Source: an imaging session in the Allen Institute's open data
# Success without a sign of control: a motor cortex cell that earned 300 rewards on noise and slow brightening

For an hour, one cell in a mouse's motor cortex was wired to a water spout. The brighter the cell, the faster the spout slid toward the mouth. The spout arrived in time on all 304 trials. The experimenter made the task harder six times, and the cell appeared to keep up, until it was coping with a setting eleven times as demanding as the first.

It looks like an excellent learning curve, yet the cell never came to respond during trials. It was slightly dimmer when the spout was travelling than when it was not. Measurement noise was enough to carry the first hundred trials. The rest depended on a slow rise in resting brightness, which every recorded cell showed.

The clearest signs of real task activity came from two neighbours that had no control over the spout. Both rose when a trial began. One also rose after the mouse licked and found nothing, and its trial response shrank from a plateau to a brief pulse as the hour went on. The two were already fluctuating together before the task started.

## The circuit and the experiment

The upper layers of motor cortex combine input from sensory cortex, thalamus and frontal areas, and pass it to the deeper neurons that command movement. They carry more than movement. Excitatory cells and the main classes of inhibitory cell respond to cues and rewards, and these responses change with learning in ways that depend on cell type (eLife 2022, 11:e72549).

A brain–computer interface asks whether this circuit can find one arbitrary neuron, the conditioned cell, and drive it on demand. In a published version of this task it could. Mice raised the conditioned cell's activity within tens of trials, while most neighbours changed little. The cell moved the spout with brief bursts, mostly in the last second before reward (Daie and colleagues, bioRxiv 2026, doi 10.64898/2026.03.03.709199). That is the standard against which this session is unusual.

Here a head-fixed female mouse, nearly six months old, was imaged with a two-photon microscope 120 µm deep in primary motor cortex, near the top of layer 2/3. Twenty-four hand-picked spots in a field about a millimetre wide, called cells below, were followed at 58 frames per second. There were three minutes without any stimulus and then 57 minutes of task.

A trial could begin only after the conditioned cell's signal had stayed low for 0.2 seconds. The spout withdrew 7 mm and a tone sounded. The spout then advanced at a speed proportional to how far the cell's fluorescence exceeded a fixed threshold. If it came back within 10 seconds, a lick released water. The spout stayed within reach until the next trial, so the mouse could also lick it when it was dry. To make the task harder, the experimenter reduced the speed bought by each unit of fluorescence, leaving the threshold where it was.

The mouse was engaged. It collected 300 of the 304 rewards, and on 87% of trials its tongue met the spout before the spout had finished its approach.

The records name neither the indicator nor the cell type, and I assume a calcium indicator. The mouse carried a Cre-dependent Cas9 gene, a tool for gene editing, but no edit is documented. Nor is the amount of previous training. The signals were weak: changes of a few percent on a steady glow, under noise of about 15% per frame. Responses below are given as a percentage of each cell's average brightness over the surrounding minute or so, with standard errors. All of them come from this one session.

## The conditioned cell rode a rising baseline

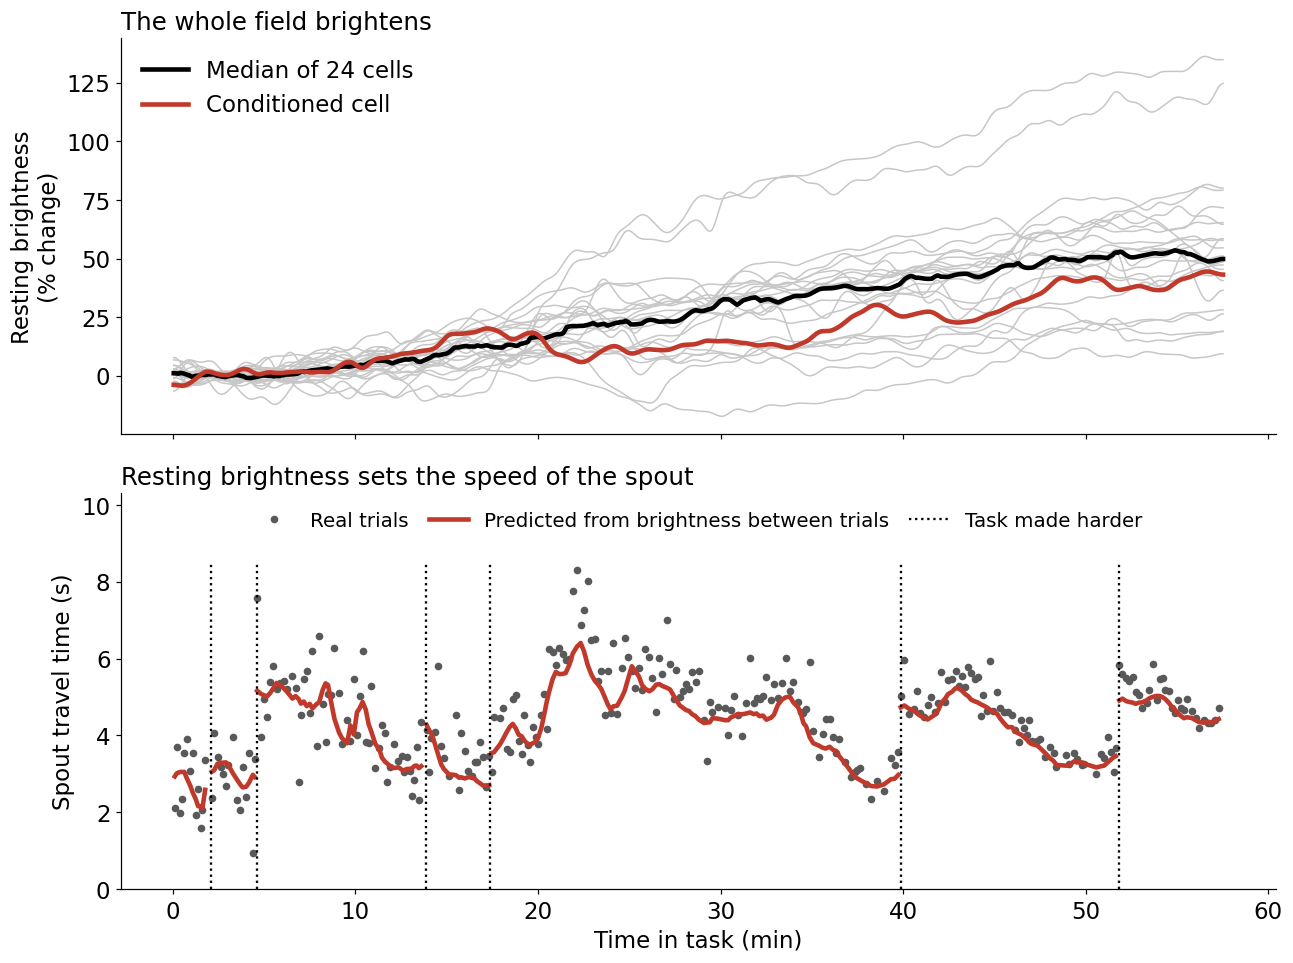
**1. Every cell brightened, and the conditioned cell less than most.** Between the first and last five minutes of the task, the median cell brightened by 52%. The range ran from 9% to 131%. The conditioned cell gained 40%, and 17 of the other 23 cells gained more. The rise began after about ten minutes and was levelling off by fifty. On top of it, individual cells wandered up and down over minutes, largely on their own schedules.

More light really was reaching the detector. The variance of the frame-to-frame noise grew in direct proportion to brightness, as it does when more photons are counted. Turning up an amplifier would have made it grow with the square. The image did drift, and several times it snapped back as if re-centred, but a simple slide out of the original focal plane fits poorly. The microscope's depth estimate stayed near zero for most of the first half hour, by which time the median cell had gained 29%. It was near zero again at the end.

The cause remains open. Resting calcium may have climbed, the indicator may have changed under prolonged illumination, or the light path may have become clearer. The gains differed tenfold in absolute terms as well, so neither one uniform optical factor nor an even background glow explains them. My guess is a change in the tissue or its optics. A general increase in firing cannot be excluded, but it would not be specific to the rewarded cell.

**2. Noise and resting brightness, with no help from trial-timed activity, moved the spout.** The spout took a median of 4.5 seconds to arrive. At each of the last five difficulty levels, the last trials were faster than the first. At the third level, for example, travel time fell from 5.3 seconds over the first eight trials to 3.2 seconds over the last eight.

The conditioned cell's brightness between trials, together with the difficulty setting, predicted 73% of the variance in travel time. For that third level it predicted a fall from 5.2 to 3.2 seconds. Within the longest stretch at one setting, 114 trials, it predicted 77% of the variance.

These changes in speed came mostly from the cell's own wandering, since the brightening shared across the field predicted at most 10% in that stretch. The cell stood 20% above its starting level at 17 minutes, 6% at 22 minutes and 30% at 38. Such swings could reflect slow changes in its firing. But seven other cells wandered more, and it did not consistently brighten in the minutes after the task became harder.

During the spout's approach the cell was 0.8 ± 0.2% dimmer than just before the trial, like the typical cell in the field. This difference was negative in every quarter of the session. When its moment-to-moment fluctuations were shifted in time and replayed through the task's rule, virtually every trial still succeeded, and slightly sooner: 4.4 seconds on average, against 4.5 with the true timing.

The mechanism is simple. The threshold sat near the cell's median brightness before the task, so every upward flicker pushed the spout forward and no downward flicker pulled it back. Random noise around the cell's starting brightness would have completed all of the first 101 trials. The harder settings needed the brightening. Without it, only 5 to 20% of the last 203 trials would have succeeded, depending on how much noise is assumed. Giving the cell the median brightening of its neighbours restored all of them.

The cell was above threshold in 66% of frames during the first five minutes, and in more than 99% during the last five. The spout therefore crept forward continuously. Part of the apparent catching up also reflects when the task was made harder, which was generally after trials had become fast.

This gave the circuit little to learn from. The spout arrived whatever the cell did, and extra activity could only bring water sooner. The feedback was also noisy, and for about 15% of the session it was stalled on an old value. All this may explain why no trial-timed response developed. This session is no evidence that the circuit was unable to learn.

## Licking moves the tissue

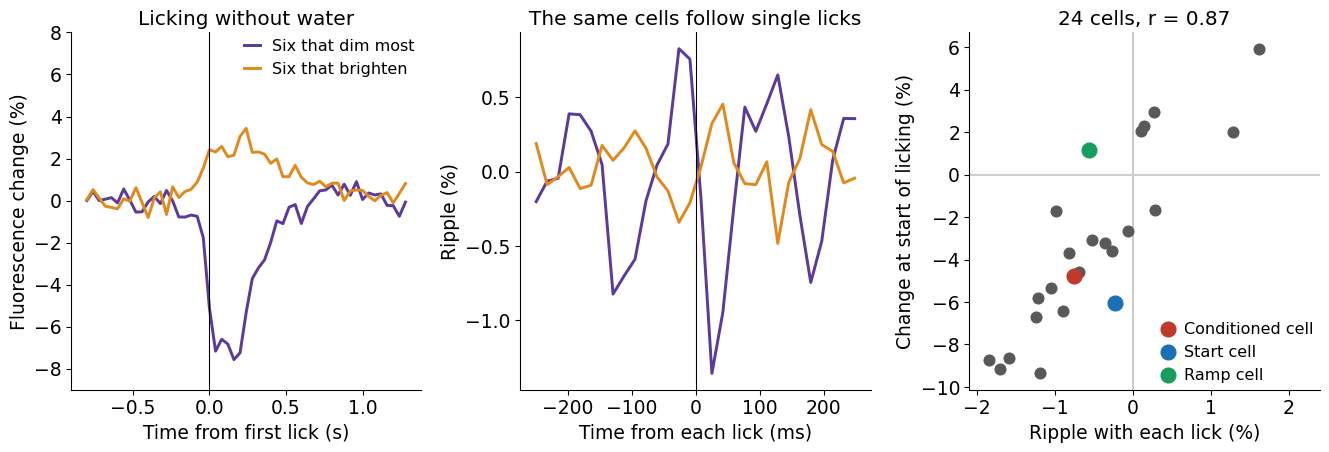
**3. The most widespread response is probably mechanical.** At the start of a bout of licking, all 24 cells changed by more than chance. Eighteen dimmed, by up to 9%, and six brightened, by up to 6%. The conditioned cell dimmed by 4.6%, and the start and ramp cells described below were affected too. The pattern was much the same without water, and it was stable between the two halves of the session (correlation across cells 0.91).

This could be mistaken for a motor command that inhibits most cells and excites a few. Its speed says otherwise. The most affected cells lost about 6% of their light within roughly 80 milliseconds. They then rippled in time with individual licks, at 6.6 per second, with most of the brightening cells in opposite phase. The size and sign of a cell's ripple predicted its response at the start of licking (correlation 0.87, or 0.86 when the two were taken from separate bouts). The image also shifted sideways by about 3 µm during drinking.

The likely mechanism is that jaw and tongue movements displace the brain, carrying some cells out of their measured spots and others further in. Licking is a recognised source of such motion, and uncorrected motion can distort the apparent link between activity and behaviour (Ryan and colleagues, Journal of Physiology 2020, 598:1809). Real lick-related firing may lie underneath.

The same caution applies to the 15 cells that brightened about a second after reward. That pattern was partly a mirror image of the lick ripple (correlation −0.54), so I do not count them as reward cells.

## Two neighbours follow the task

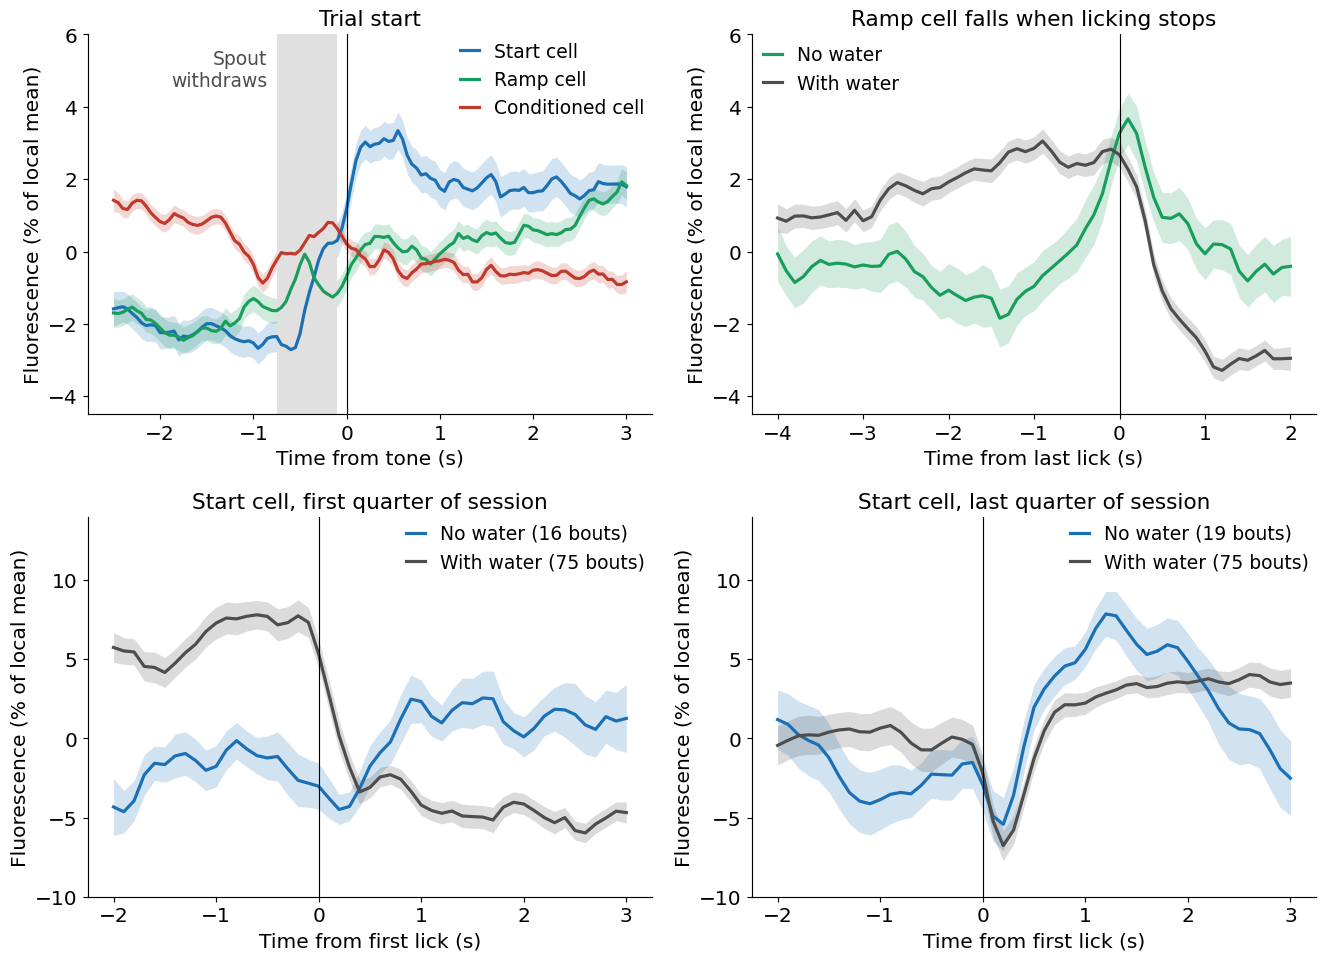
**4. Two of the 24 cells rise during the approach, on different schedules.** Only these two were reliably brighter while the spout travelled than just before the trial. Twelve others, including the conditioned cell, were slightly dimmer, by about 1 to 2%.

The first, which I call the start cell, rose by 4.9 ± 0.4%. It did so in two steps of similar size. One began about 0.3 seconds after the spout started to withdraw, before any tone. The other was complete within about 0.15 seconds of the tone, which is also when the spout began to advance. On individual trials the cell could swell by 20 to 40% for several seconds.

The second, the ramp cell, rose by 2.8 ± 0.3% and on average climbed gradually as the spout approached. It peaked around the reward, stayed high during drinking, and fell steeply once licking stopped. Its lowest point came about 3.3 seconds after reward, some 7% below its peak.

These two are the best candidates for real neural signals. Coarsely measured brain motion and licking accounted for only 5% of the start cell's fluctuations and 16% of the ramp cell's, against up to 47% in other cells. After discounting motion, licking and everything predictable from the other 22 cells, their rises were still 3.7% and 2.5%. Across the population, the response during the approach was unrelated to the lick ripple (correlation −0.10).

The start cell's two steps suggest input that reports salient events, or the movements they provoke. The ramp cell could reflect expectation of water, or licking and its preparation. It needed neither an approaching spout nor water itself, for it climbed just as high when the mouse licked the dry, stationary spout.

**5. The start cell rises after licks that find no water, most strongly late in the session.** Between trials the mouse sometimes tested the dry spout, typically for less than half a second. There were 61 such bouts with no new trial in the following two seconds. After them, the start cell was 5.8 ± 1.0% brighter than before, the largest increase of any cell. The rise peaked just under a second after the last lick and occurred on 77% of occasions. The ramp cell, already falling by then, was up by 2.2 ± 0.8%. The conditioned cell did not change.

The rise was not simply recovery from the previous reward. At matched delays after reward with no licking, the start cell fell by 2.3%. A rise of 4.2% also survived discounting motion and the other cells.

Rewarded licking left both cells about 4% below their level before the bout on average, but in the start cell this contrast changed greatly over the hour. In the first quarter of the session it rose 2.7 ± 1.3% after dry licking and fell 11% after rewarded licking, from the high level it had reached during the approach. In the last quarter it rose after both, by 8.2 ± 2.0% and 3.7 ± 1.3%.

The start cell thus responds both when the spout is taken away and when it proves empty. It might signal water being wanted and not available, yet its response to the empty spout grew as the mouse drank more. The mouse may simply fidget or become alert at both moments. Dry bouts were also shorter than rewarded ones and fell at a different point in the trial, so this is not a controlled test of reward omission.

## What changes and what stays

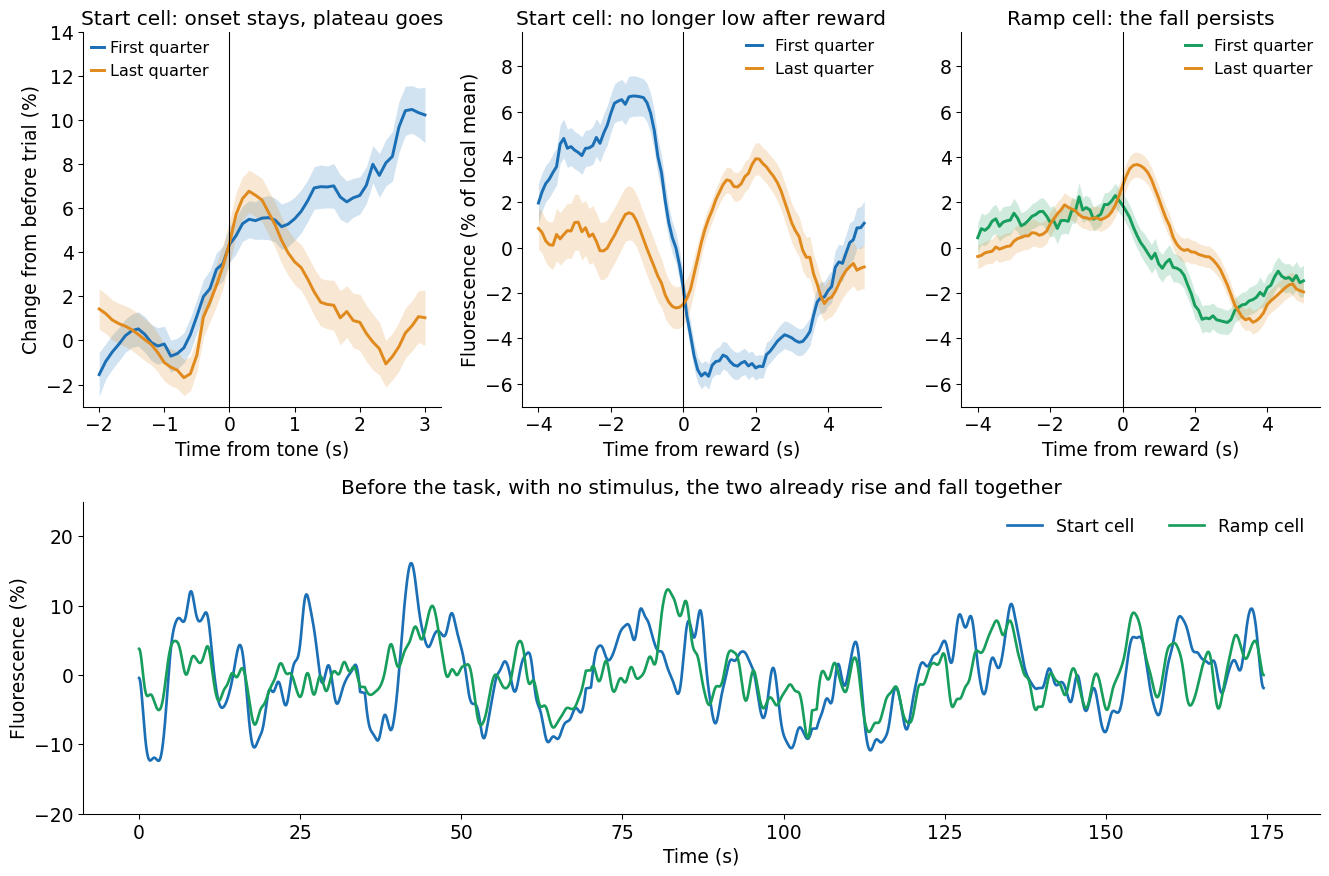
**6. The start cell keeps its response to trial onset but stops sustaining it.** Early in the session it stayed high throughout the approach, fell sharply at the first lick, about 0.6 seconds before the water, and then stayed low. Late in the session it subsided within two seconds of the tone. From 1.5 seconds after the tone until licking began, it stood 7.9 ± 1.0% above its pre-trial level in the first quarter and 1.2 ± 1.3% in the last. Its dip of 6 to 8% at the first lick, probably in part mechanical, remained throughout.

The gap between its level during the approach and its level two to three and a half seconds after reward was 9.4% in the first quarter. It then shrank to 6.2%, 2.2% and finally −0.7%, each with an error of about 0.9%. Motion or shared signals may account for the late bump after reward. With those discounted, the gap still shrank from about 6% to under 1%.

The cell had not faded or drifted out of view. Its response in the first second after the tone was 5.1% in the first quarter and 6.3% in the last. Its overall fluctuations were at least as large at the end. The ramp cell was steadier, with gaps of 3.7%, 5.3%, 4.3% and 2.2%, though its fall came later toward the end.

One cell can therefore keep the first part of a response while losing the rest within an hour. This suggests two separate influences: a brief drive at trial onset, and a sustained one that depends on the animal's state. Waning thirst is a plausible cause of the change. Licks in the three seconds after reward fell from 10.0 to 6.4 between the first and last quarters, and three of the four uncollected rewards came in the final five trials. The mouse might also have stopped making an effort that the task never required. Both ideas are guesses, since thirst, practice and elapsed time all advanced together.

**7. The two cells were coupled before the task began.** In the three minutes without any stimulus, the start cell and the ramp cell rose and fell together in waves lasting several seconds. These waves were as large as their average task responses or larger. Their correlation was 0.55, compared with 0.12 for the average pair and at most 0.25 when one trace was shifted in time, although about ten of the 276 pairs were more tightly coupled. It remained 0.43 after removing the main fluctuations shared by the other cells. During the task it was 0.40.

They are not one cell measured twice. Their frame-to-frame noise was unrelated, and their task responses had different time courses. More probably they share an input that varies with movement or arousal, which trial events then recruit at regular times. The coupling was in place before this day's task and was no stronger during it.

Across all pairs, the pattern of correlations at rest resembled that in the task only modestly (0.33). Some of that resemblance probably reflects shared sensitivity to tissue motion.

## What this session shows

In this patch of upper motor cortex, three signals overlapped. A brightening over tens of minutes affected every cell and kept the spout arriving as the task grew harder. A jolt lasting a fraction of a second accompanied licking and was probably mechanical. Between these timescales lay activity lasting a few seconds, clear in two cells, that followed trial onset, the approach of water and licking.

Two of 24 is not an estimate of how many motor cortex neurons follow the task. The cells were hand-picked, the signals were faint, and light from surrounding processes was not removed. Running was not recorded, and I had no measure of pupil size or body movement, so the two cells may be reporting actions that went unmeasured.

The firmest result concerns the conditioned cell. It supplied the signal for 300 rewards under an elevenfold rise in difficulty, while showing no sign of being driven at the moments that mattered.

